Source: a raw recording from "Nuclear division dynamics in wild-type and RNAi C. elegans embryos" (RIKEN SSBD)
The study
A collection of 3D time-lapse recordings of early C. elegans embryos, either wild type or with one gene silenced by RNAi, made to measure nuclear division dynamics.

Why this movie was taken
It is one recording of many, not chosen for what it shows, so it may be uneventful. It films one embryo after RNAi of rpb-2 (C26E6.4), a gene for an RNA polymerase II subunit. The collection also has a second rpb-2 RNAi recording and wild-type (N2) recordings. Imaging is label-free DIC: there is no fluorescent marker, and contrast comes from optical differences within the embryo. The six panels are six focal planes of the same embryo, 3.5 µm apart, in reading order (top row left to right, then bottom row), so a nucleus can pass from one panel to the next. Scale 0.158 µm per pixel. Anterior is not marked. 175 frames, 40 s apart, from 0 to 116.0 min; time since fertilisation is not recorded and no clock is printed. Each frame was shrunk and divided by its median brightness, so overall brightness changes over time cannot be read. 98 frames are missing from this copy and are black; events in those gaps cannot be seen or timed.

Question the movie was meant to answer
When and where do nuclei divide in the early embryo when rpb-2 is silenced, and does this differ from wild type?

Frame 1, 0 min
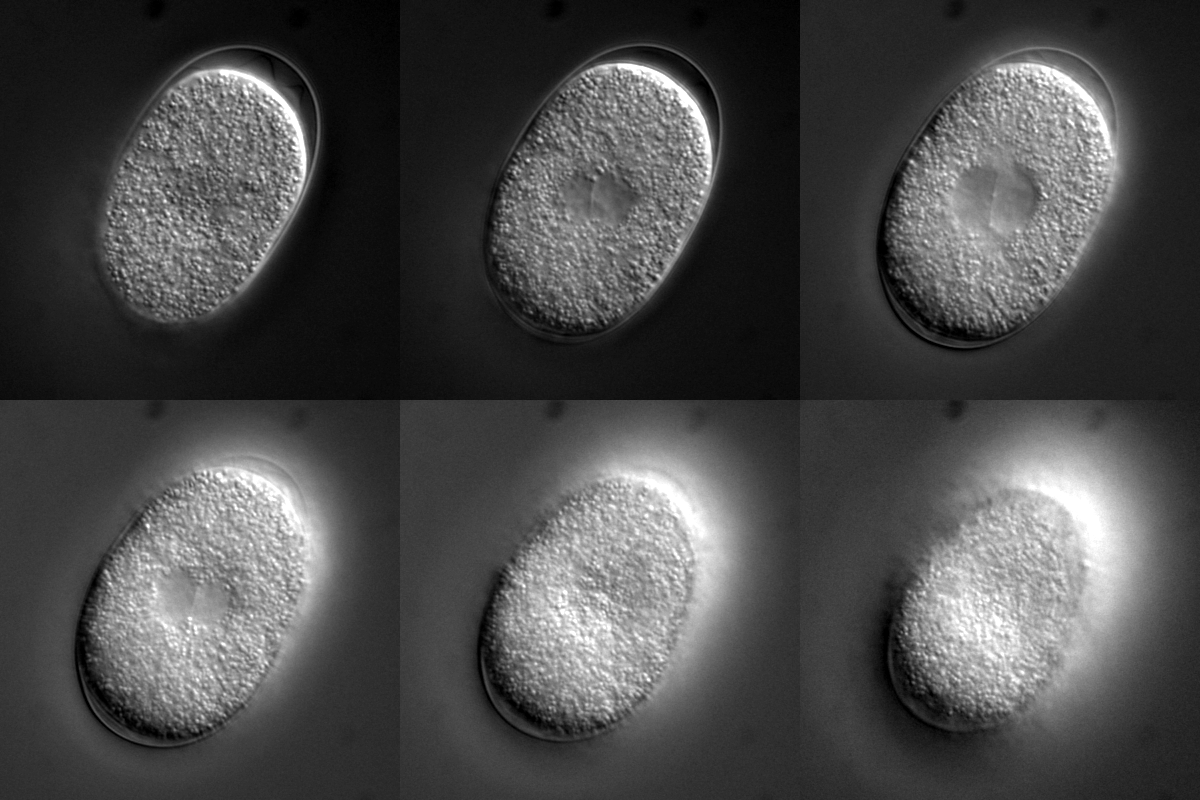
The embryo is a fertilised one-cell C. elegans zygote (P0) about to enter its first mitosis. Its egg and sperm pronuclei are already pressed together near mid-embryo, as two smooth, granule-free discs in the second to fourth planes with a thin straight interface where their envelopes meet. Yolk granules and other organelles fill the surrounding cytoplasm and give it its grain, and the eggshell stands off from the cell mainly at one end.

In wild type, microtubules from the sperm-derived centrosomes bring the pronuclei together, then centre and rotate the complex so that the spindle forms along the anterior–posterior axis. Centrosomes normally sit at the edges of the pronuclear interface; here that interface lies roughly along the embryo's long axis, so rotation is probably nearly complete. Both envelopes still look intact, and no spindle or furrow is visible, consistent with late prophase. I cannot yet tell anterior from posterior.

RPB-2 is the second-largest subunit of RNA polymerase II. The first divisions run largely on maternal RNA and protein, with zygotic transcription known to begin around the four-cell stage. Losing it should therefore spare early cleavage and alter later division timing, especially in the gut lineage, unless RNAi also impaired the mother's oocytes. This frame shows no obvious defect.

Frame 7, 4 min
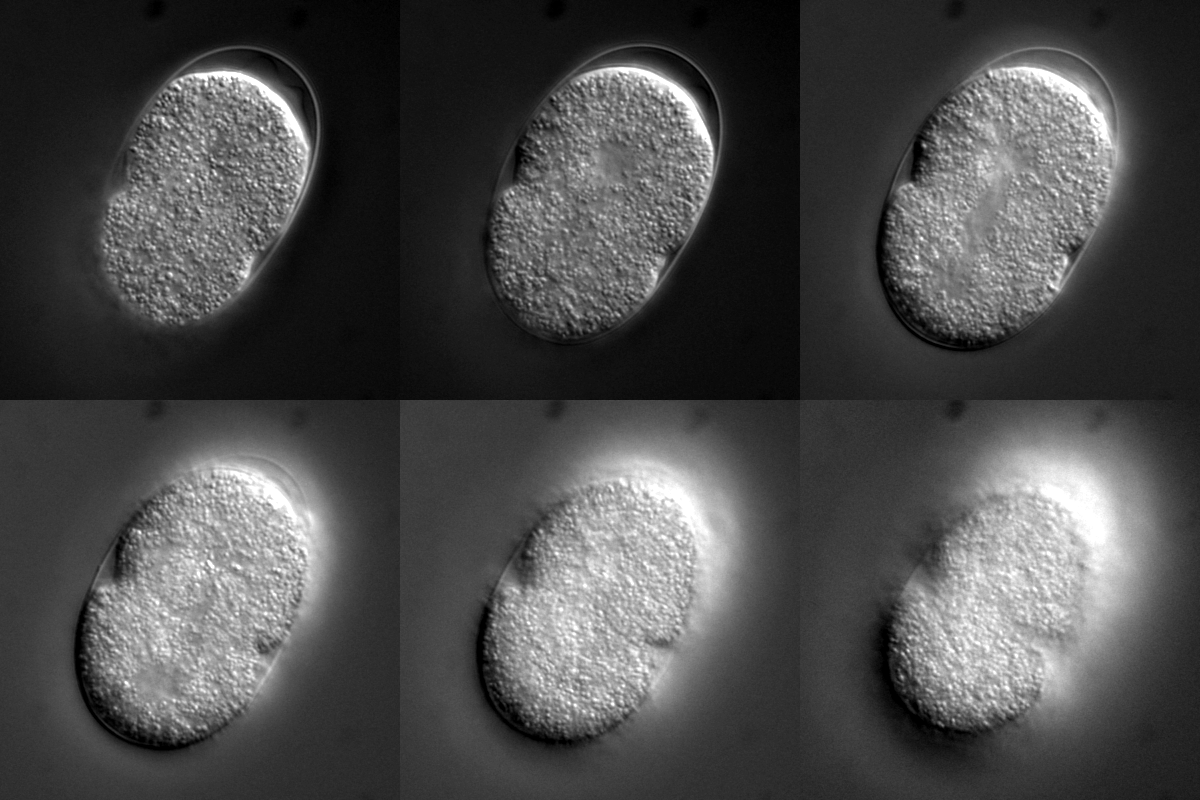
P0 has gone through its first mitosis as far as early cytokinesis. By about 1 min the paired pronuclei had shrunk to one blurred smooth patch, so their envelopes were breaking down and microtubules could reach the chromosomes. By 3 min smooth, granule-poor zones lay along the long axis, as expected of spindle and asters excluding yolk, which supports near-complete rotation. Chromosomes cannot be resolved, so I cannot time anaphase onset.

Between 3 and 4 min the cortex began to furrow from opposite sides, somewhat obliquely. Signals from the asters and spindle midzone probably activate RhoA there and assemble a contractile actomyosin ring. The furrow lies slightly nearer the end opposite the wide eggshell gap. If wild-type asymmetry holds, that end is posterior and will become the smaller P1, with AB at the gap end.

So far this looks like normal maternally driven cleavage, which does not test whether rpb-2 silencing worked.

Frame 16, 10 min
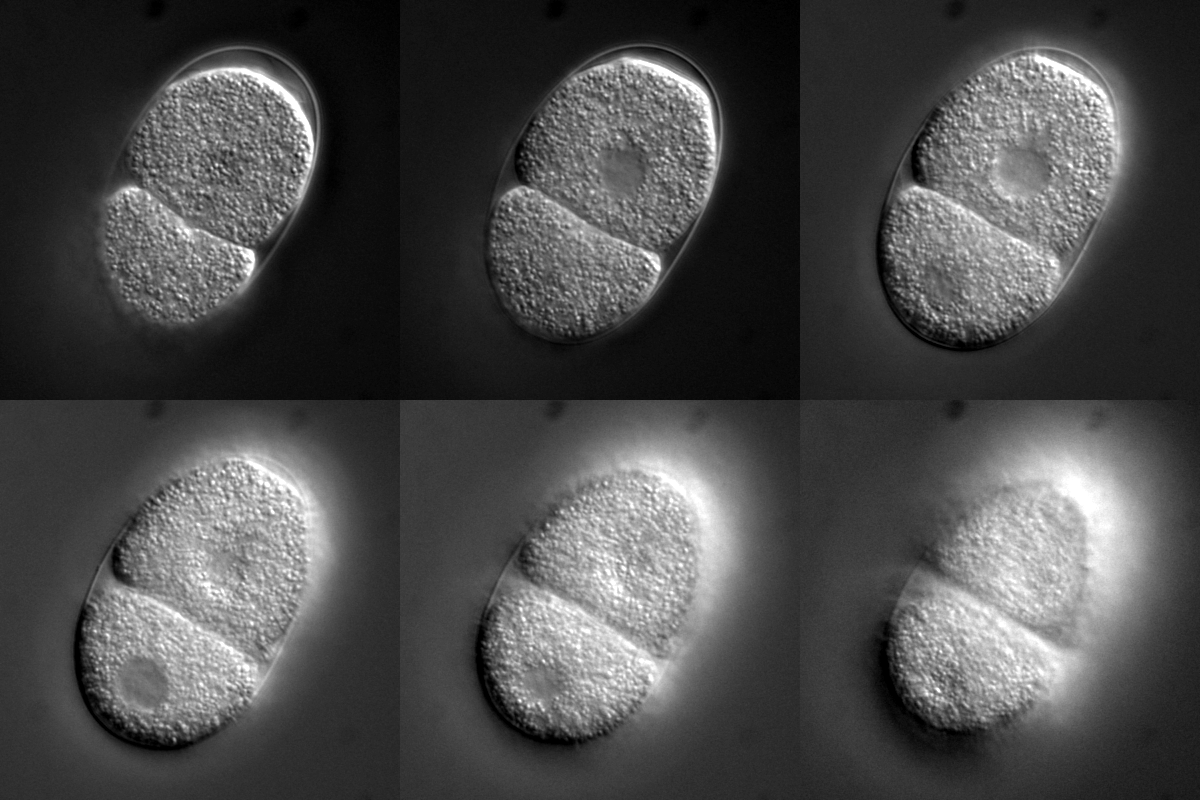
P0 has finished dividing into two cells of unequal size, and both daughters are now in interphase. Cytokinesis was complete or nearly so by 8 min, though its end falls in a gap. The larger cell lies at the wide eggshell-gap end and the smaller at the other, supporting AB and P1 respectively. In wild type, PAR polarity produces this asymmetry by pulling the spindle posteriorly.

Each daughter had re-formed a small, granule-free nucleus by 8 min, and both nuclei enlarged by 10 min, AB's more clearly. Decondensing chromatin and import through nuclear pores probably drive this swelling while DNA replicates; early embryonic cycles lack substantial gap phases. P1's nucleus also shifted from the third and fourth planes toward the fourth and fifth.

Neither nucleus has broken down, so AB's usual lead into mitosis is untested. rpb-2 silencing has not visibly disturbed this asymmetric division or nuclear reassembly.

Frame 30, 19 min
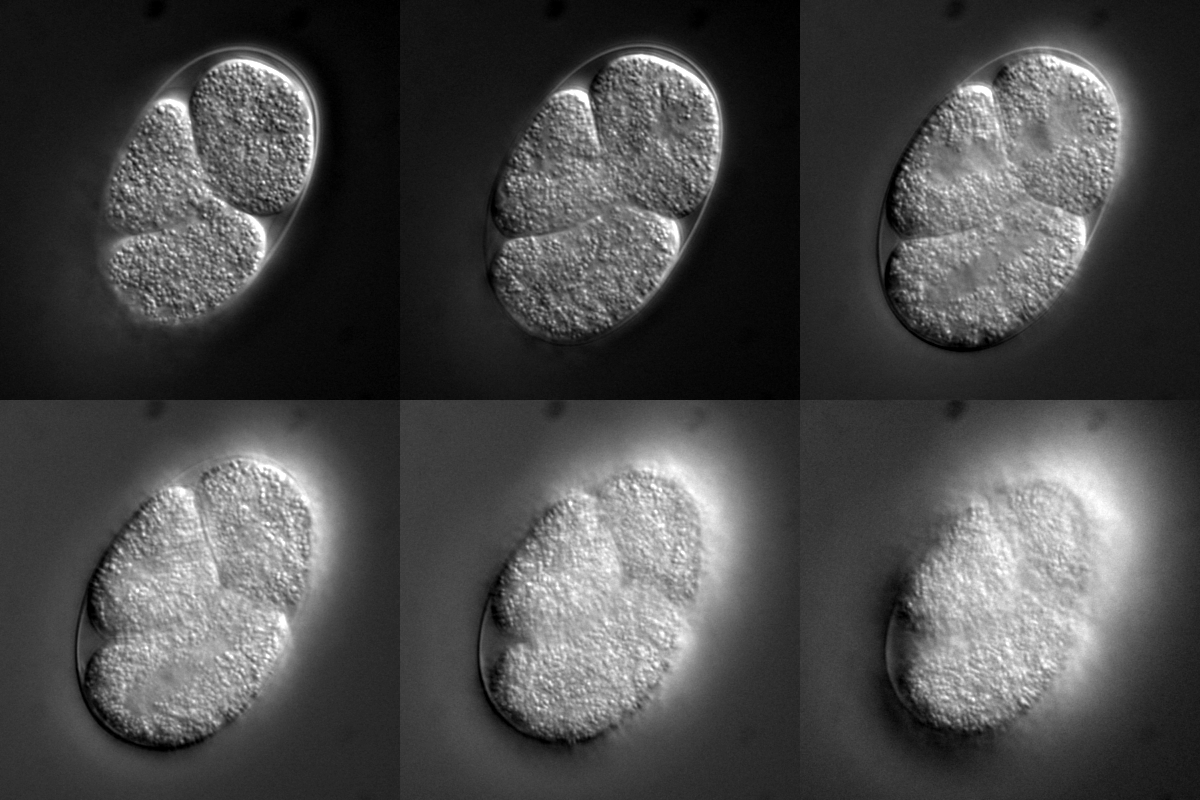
AB has divided ahead of P1, and P1 is now in mitosis. Both cells enlarged their nuclei through 13 min. By 16 min AB's had collapsed to a small, irregular clear patch, indicating envelope breakdown, while P1's remained round and moved nearer mid-cell, probably drawn by centrosomal microtubules. By 19 min a furrow separates two AB daughters, with smooth zones probably marking asters or re-forming nuclei. The membrane is faint in middle planes, so I cannot confirm closure.

P1's round nucleus has given way to elongated clear zones roughly along the embryo's long axis, as expected of its spindle. In wild type, AB leads by about two minutes because PAR polarity enriches mitotic activators such as PLK-1 in AB and checkpoint signalling delays P1. This order is preserved, but frame gaps prevent measuring the lag.

The daughter lying alongside P1 is probably ABp, the other ABa. Maternal control still appears sufficient, leaving RNAi effectiveness untested.

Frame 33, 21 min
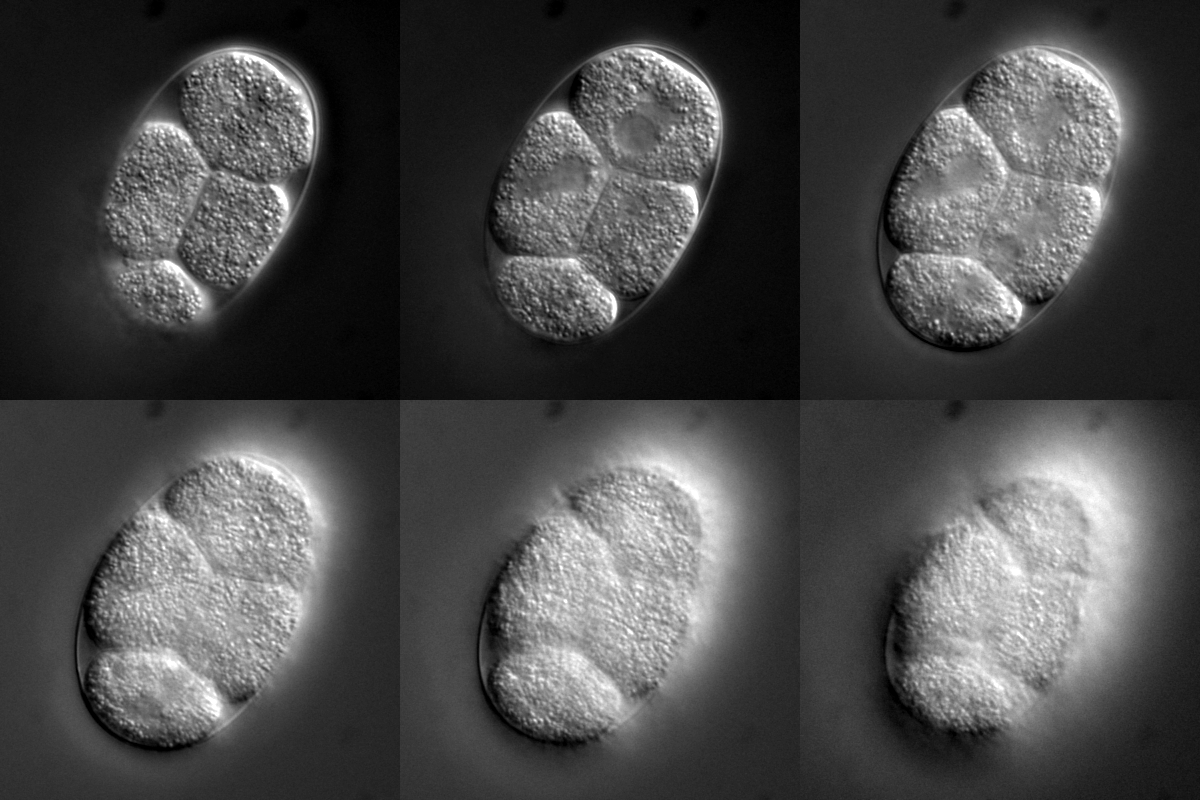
P1 has divided, taking the embryo to four cells: between 20 and 21 min the single posterior cell was replaced by a larger cell along one flank, EMS, and a smaller one at the posterior pole, P2. The new membranes span several planes, but I cannot confirm the end of abscission.

The AB pair meanwhile shifted. One daughter spread over the anterior end while the other slid posteriorly, giving the wild-type rhombus in which ABp touches both P2 and EMS while ABa stays away from P2. This firms up ABa and ABp. Spindle elongation inside a tight eggshell probably forces the skew. ABa has a round, re-formed nucleus and ABp a granule-free patch; EMS and P2 show only vague clear zones, consistent with their later mitotic exit.

In wild type, P2 contact induces ABp through Notch and helps specify EMS's gut daughter through Wnt. These fates need new transcription, so this is where rpb-2 loss could begin to matter, but nothing visibly abnormal has appeared.

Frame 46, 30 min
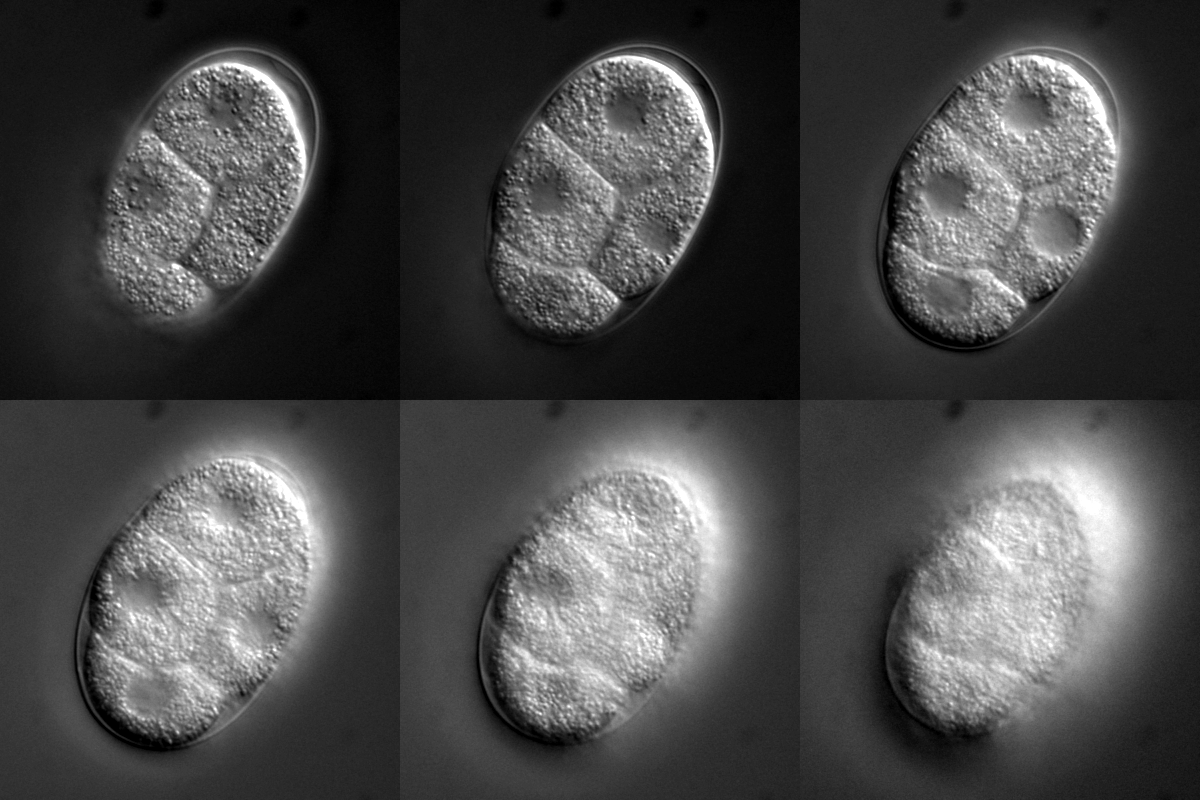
All four cells are now in interphase or early prophase, each with a rounded, granule-free nucleus. At 23 min ABa and ABp already had distinct nuclei while EMS and P2 showed vaguer patches. By 30 min EMS has a sharply rounded nucleus near its outer side and P2 has one in the third and fourth planes, so the P1 daughters have completed nuclear reassembly. Import and decondensation probably continue during DNA replication.

The cells have also flattened against one another: the notches between them have largely closed, and the mass has drawn back from the anterior shell. Falling cortical tension after division, with cadherin-based adhesion, would explain this. ABp still touches P2, so the contact needed for Notch signalling persists.

In wild type, EMS starts transcribing gut-fate genes about now, whereas PIE-1 represses RNA polymerase II in P2. DIC cannot show transcription, and with no nucleus broken down, rpb-2 loss has not visibly affected this cycle.

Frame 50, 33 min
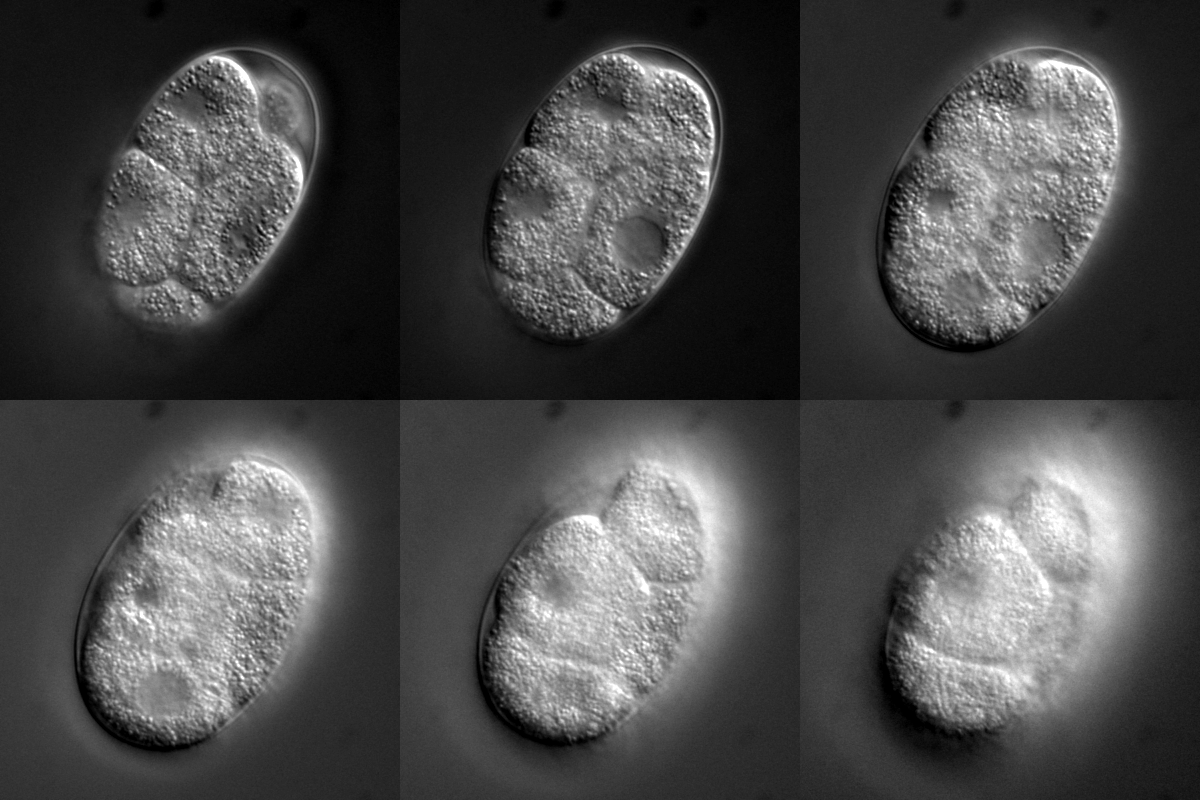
ABa and ABp have divided almost together, making a probable six-cell embryo, while EMS and P2 remain before mitosis. By 31 min both AB nuclei had become small, irregular clear patches, consistent with envelope breakdown; by 33 min each cell had a daughter in the shallow planes and another in the deep planes, with clear zones probably marking asters or re-forming nuclei. Anaphase and furrow onset cannot be timed across the gap, and I cannot confirm abscission.

The daughters' separation through depth fits the wild-type left–right spindles. The deep ABp daughter reaches farther anteriorly than its sister, resembling the skew that in wild type places left daughters forward and establishes chirality, driven partly by actomyosin flows. Stack orientation is unstated, so I cannot assign handedness.

EMS keeps a large, round nucleus and P2 a smaller one, preserving the AB-first order of wild type. rpb-2 loss has not visibly disrupted this round; later gut-lineage timing should be more informative.

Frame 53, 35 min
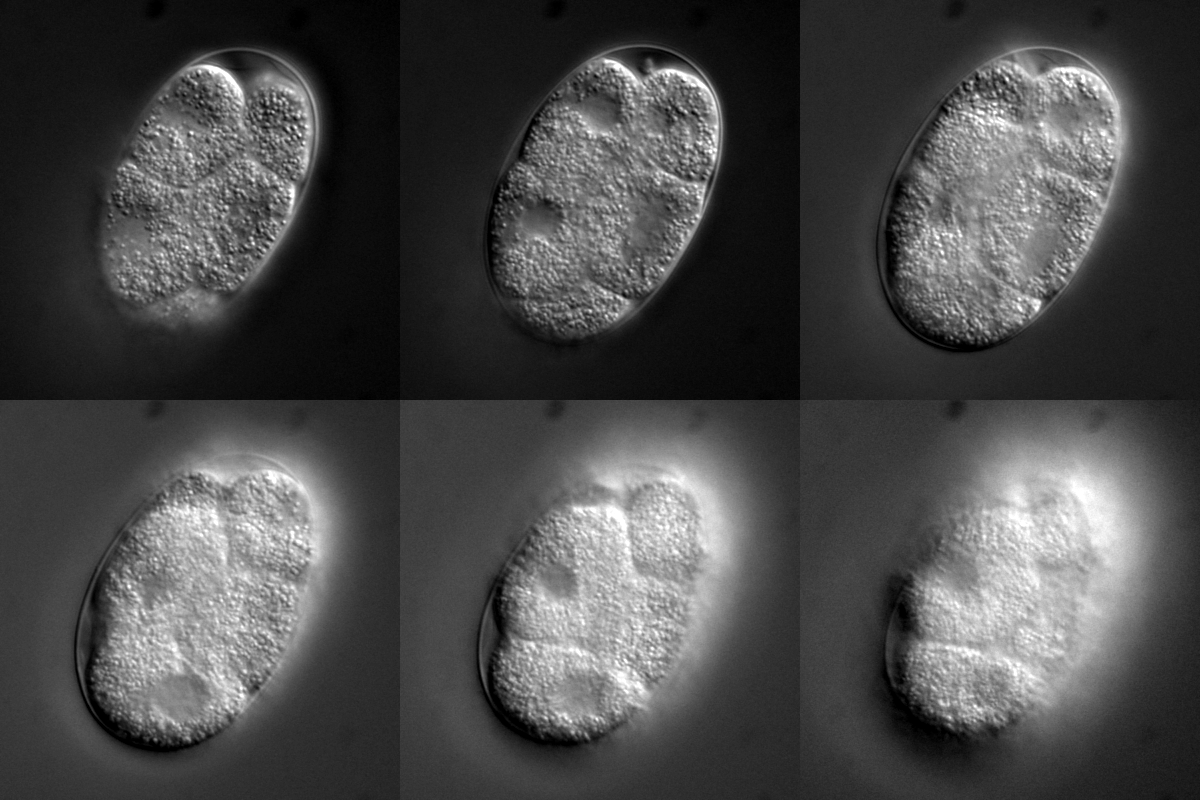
EMS is now entering mitosis while P2 lags behind it. EMS's round nucleus blurred, then gave way within about a minute to an irregular clear zone stretched along the embryo's flank in the second and third planes. This suggests that its envelope has broken down and a spindle is assembling roughly along the anterior–posterior axis; the chromosomes are unresolved. In wild type, Wnt and MES-1/SRC-1 signals from P2 align this spindle so that the daughter touching P2 becomes the gut founder, E. P2 keeps an oval nucleus in the fourth plane, near the EMS border, so EMS leads as in wild type.

The four AB daughters are re-forming compact, granule-free nuclei and flattening together, consistent with mitotic exit. The ABa daughter that lay mainly deep now also reaches the shallowest plane, so the cells are still rearranging after division, probably through cortical tension, adhesion and eggshell confinement. The embryo remains at six cells, with no visible effect of rpb-2 loss on this mitotic order.

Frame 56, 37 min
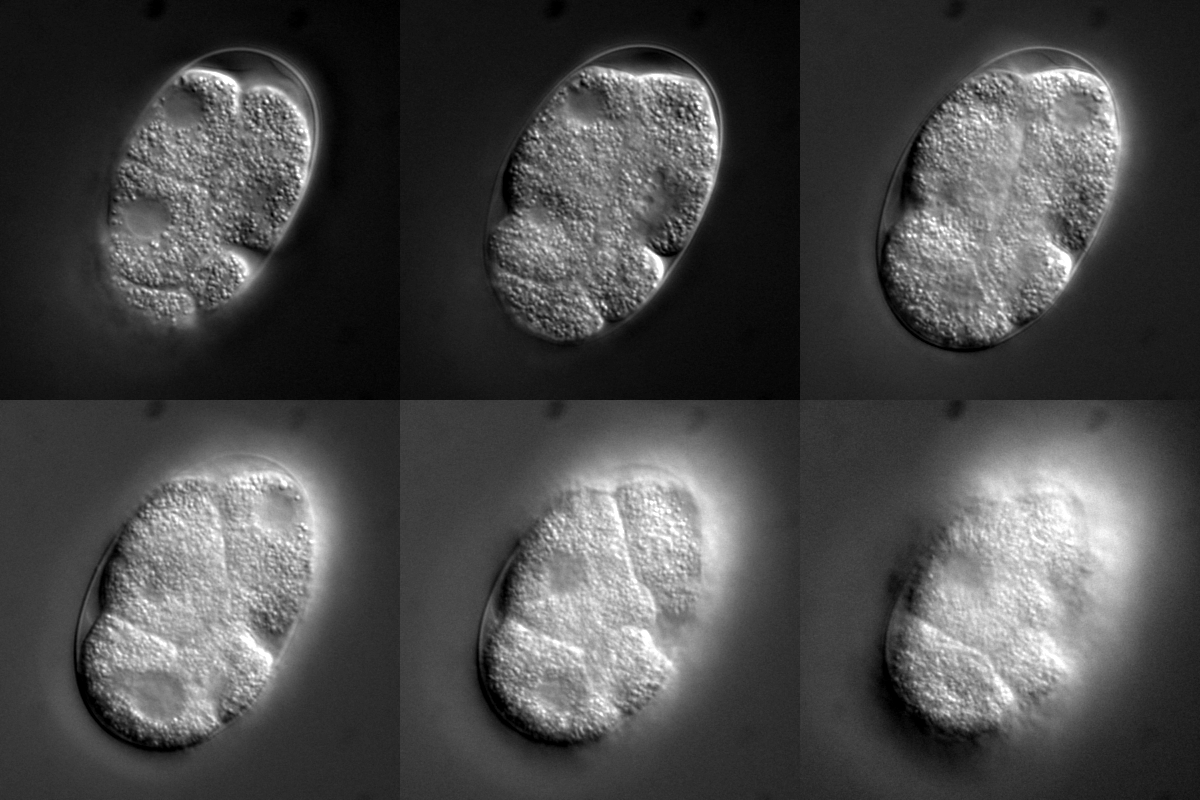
EMS has divided along the anterior–posterior axis, making a probable seven-cell embryo. A deep notch now separates its two daughters on the outer flank: the anterior one should be MS, and the small, rounded one against P2 should be E. Anaphase and furrow onset fall mostly in the short gap, and I cannot confirm abscission. Small, irregular clear patches in MS and a vaguer clear zone in E fit re-forming nuclei. E's rounded outline suggests that its cortex is still tense from cytokinesis.

P2 keeps a large, oval nucleus, so it still lags behind EMS as in wild type. The AB daughters are back in interphase: their nuclei have grown rounder and larger, especially in the shallow ABp daughter, while their notches flatten.

The division's position suggests that maternal spindle cues worked, but does not show that E has gut fate. In other work, blocking transcription makes E's daughters divide early and fail to ingress, so the cycles ahead are the real test of rpb-2 loss.

